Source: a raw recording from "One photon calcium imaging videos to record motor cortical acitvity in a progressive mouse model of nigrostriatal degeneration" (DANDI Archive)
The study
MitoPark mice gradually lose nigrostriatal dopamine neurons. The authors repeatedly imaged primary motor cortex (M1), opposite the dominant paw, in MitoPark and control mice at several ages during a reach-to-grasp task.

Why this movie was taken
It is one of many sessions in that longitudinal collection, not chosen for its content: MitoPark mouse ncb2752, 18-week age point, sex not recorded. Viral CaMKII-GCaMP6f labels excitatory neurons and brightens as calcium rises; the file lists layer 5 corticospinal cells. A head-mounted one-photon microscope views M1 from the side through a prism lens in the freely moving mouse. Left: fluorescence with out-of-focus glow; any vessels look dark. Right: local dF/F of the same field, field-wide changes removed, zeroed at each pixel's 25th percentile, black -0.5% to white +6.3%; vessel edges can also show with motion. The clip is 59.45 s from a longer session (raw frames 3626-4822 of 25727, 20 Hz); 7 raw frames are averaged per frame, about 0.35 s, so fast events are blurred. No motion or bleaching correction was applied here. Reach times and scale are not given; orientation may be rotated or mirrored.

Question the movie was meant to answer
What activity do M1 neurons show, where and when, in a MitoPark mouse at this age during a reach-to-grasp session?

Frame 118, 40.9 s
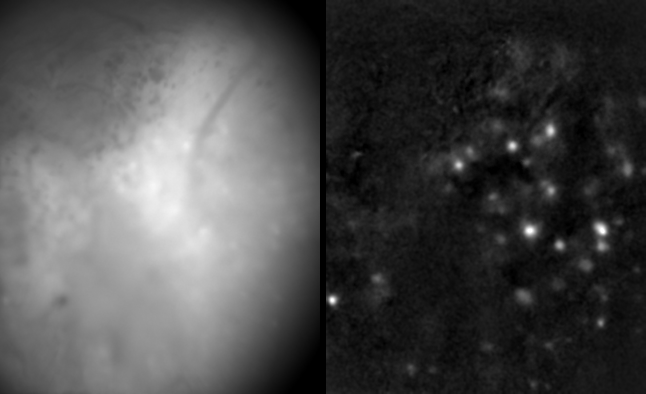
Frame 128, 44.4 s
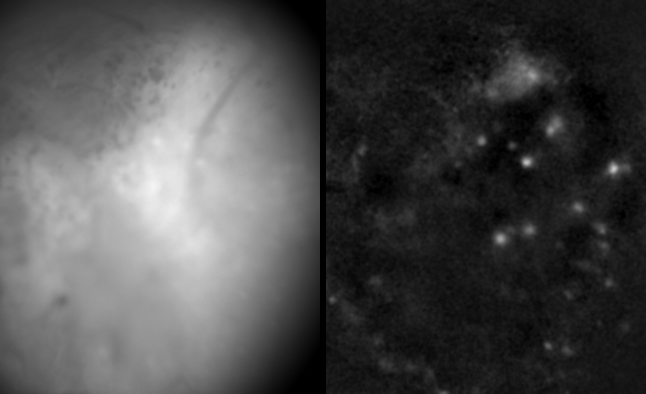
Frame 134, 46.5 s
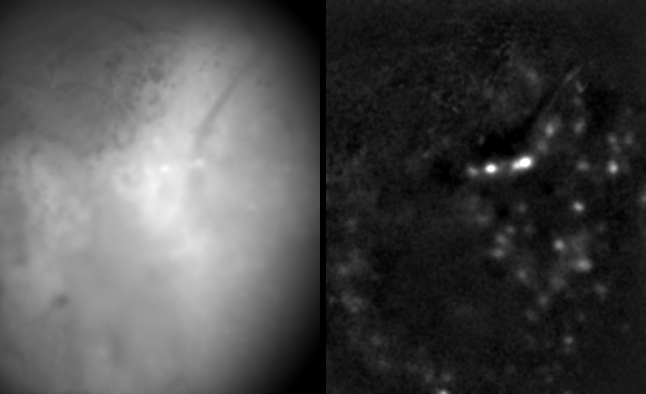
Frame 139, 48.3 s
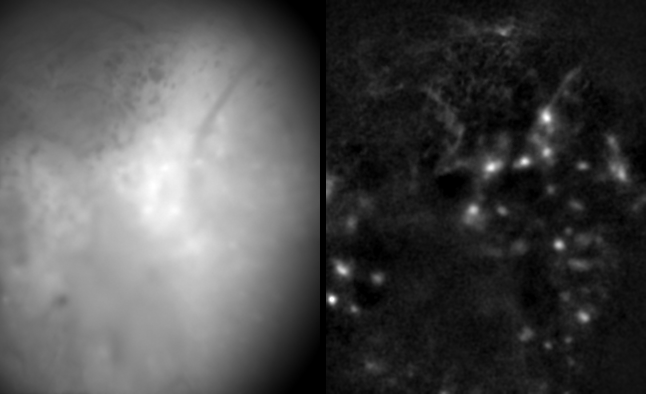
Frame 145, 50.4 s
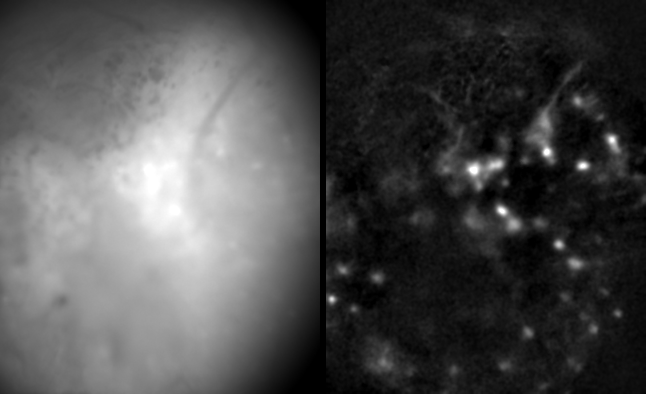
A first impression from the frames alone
Two nearby neurons hold activity for about 10 and 20 s, in different parts of the clip, against a usual bout of 1-2 s. Seen: the first cell is visible in almost every sampled frame from 13.3 to 23.8 s and not evident afterwards. The second is not evident before about 37 s, then sits at one place in every sampled frame from 38.8 to 59.5 s, weakening only around 44-46 s. It spans groups that form and dissolve around it (40.9, 46.5, 50.4, 54.2, 56.0 s). The notes follow the first cell only locally and do not join up the second. Inference: a minority of cells may carry a slow, state-like signal (posture, engagement, arousal) under the fast turnover, and the slow signal may pass between neighbours. Slow focal drift that brings different cells into focus in each half could look the same. A nearly always-active cell would also pair by chance with many others, which could weaken the long-range pair in the summary if this is its member.

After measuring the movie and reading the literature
Some motor cortex cells stay active unusually long
Two neighbouring mouse motor cortex cells are active for much longer than a single flash (one for about 12 seconds, the other in repeated bursts over about 21 seconds), but 73 of 493 bright spots in six clips, including two healthy mice, have bouts of 10 seconds or more, and nothing shows that one cell hands its signal to the other.

Pyramidal cells in this motor cortex field mostly flicker, but two neighbours stay on longer. Cell A is active from 12.9 to 24.8 s. Cell B is silent until about 38 s, active from 38.5 to 43.4 s, and again from 45.8 s to the clip's end. Both appear in raw fluorescence. Two parts of the report fail. B's '20 s' is two blocks made of seven bursts. The usual bout is a median of 3.1 s, with a 90th percentile of 8.0 s, although single events last about 1.6 s.

What cannot be tested comes first: there is no behaviour, no spiking and no full-rate trace, so posture, engagement or arousal remain guesses.

Focal drift is a poor explanation, because sharpness, position and spot width are stable. Neighbours alternating at one spot would move its centre, which does not happen. A handover is not supported: 8% of near and 11% of far pairs are as anticorrelated as A and B.

The pair are extreme among bright cells here, but not a separate kind. Bouts of 10 s or more occur in 73 of 493 bright spots over six clips, 26 of 171 in the two control mice. A shuffling test finds slow modulation in 19-33% of spots in every movie, but it has low power and A itself is not significant (p=0.14); an onset-clustering test found nothing. Removing a 1.4 s decay leaves A first of 172 by half-max bout, but cuts B's longest bout to 6.6 s. Indicator decay and averaging therefore make much of B's apparent persistence and some of A's.

One unplanned result deserves a better test. In the same mouse two weeks later, A's counterpart again shows a 12.6 s bout; B was not re-found. Over 70 of 172 matched spots, longest half-max bout correlates at 0.62, against about zero for swapped neighbours and 0.16 for decoys. With the 25% threshold it is only 0.24, and in compact bright spots 0.37. It is one mouse and two one-minute clips, and spot-specific indicator decay could cause it.

The source paper (PMC13252005) analyses event rate, area, correlation and grasp modulation, not persistence, in the parts I read. The nearest known result, PMC12407892, already describes heavy-tailed single-neuron timescales in mouse cortex. This is a new case of a known kind. Full sessions with paw video, in several mice, would settle both the state signal and the recurrence.

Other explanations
1. Focal drift or motion, about 3%. Against: flat sharpness, motion at most 0.4 px, constant spot widths. Half-clip preference is not significantly clustered in space, although Moran's I (0.056, p=0.08) is close to the limit.
2. Signal passed between neighbours, about 3%. A-B slow correlation is -0.58, but 8% of near and 11% of far pairs are at least that negative, and near pairs average +0.07. A silent gap of about 14 s separates them.
3. Adjacent cells alternating at one spot, about 5%. Against: fixed centroid and width. Cells stacked in depth cannot be excluded in one-photon data.
4. A separate class of slow cells, about 9%. Against: the range is continuous; largest z in log half-max bout is 2.5 here, though it reaches 4.6 in one other movie. For: duration is partly spot-specific.
5. Slow indicator decay as the main cause, about 20%. For: A's decay time is 3.8 s, near the 90th percentile of 3.9 s (median 2.1 s), bout length correlates with decay within the session (0.64), and B's block splits on deconvolution. Against: A keeps a 7.7-11.5 s bout at every decay tried.
6. Parkinsonism-specific persistence: not supported; 26 of 171 bright control spots have bouts of 10 s or more. No group comparison was powered.

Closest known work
Nearest, PMC12407892 (passages opened): single-neuron timescales across the mouse brain from Neuropixels, tens of milliseconds to several seconds within each region, with a heavy tail and infra-slow neurons even in cortex. Same: a continuous heavy tail. Different: spikes and autocorrelation, no calcium bouts, no tracking over weeks in the passages read. Left as new: only a calcium-bout example in freely moving mouse M1, plus the one-mouse hint that bout length recurs over two weeks.
PMC13252005 (source, large parts opened): same dataset; tracks cells across ages for movement modulation only.
PMC9732016 (keyword passage opened): corticospinal calcium activity grows in amplitude and duration with lever-press learning; task-locked.
PMC12192352 (passages opened): GCaMP6f microendoscopy in macaque motor cortex; sequences up to 2 s; neurons not routinely tracked across sessions.
PMC5766587 (abstract only): isolated mouse cortex fires on timescales from milliseconds to tens of seconds.
PMC6287088 (abstract only): single-neuron timescales in macaque dorsal premotor cortex.

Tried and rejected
Onset clustering against uniform event times: 0-4% of cells at p<0.05 in all movies. It goes against slow modulation at face value; I give it little weight because it had no positive control and fused events hide onsets.
Within-clip split-half scaled to each cell's overall peak: negative in 6 of 6 movies. Replaced by own-half scaling because only one half can hold the peak; the replacement was chosen after seeing the first result.
The similarity transform alone left matched A about 4.7 px off; a quadratic refinement using positions only was added.
Decay times for A and B failed with the first method.
MitoPark against control bout lengths look alike, but one clip per session cannot test a group difference.
Could processing produce it? Averaging 7 frames and the indicator's decay fuse bursts, clearly so for B. The 25 px blur subtraction did not create the cells, which are in the raw panel. Zeroing at the 25th percentile would hide any cell active most of the clip, and the 60 s excerpt cuts off B's bout, so the tail is probably underestimated. The clip is 1,197 of 25,727 raw frames.

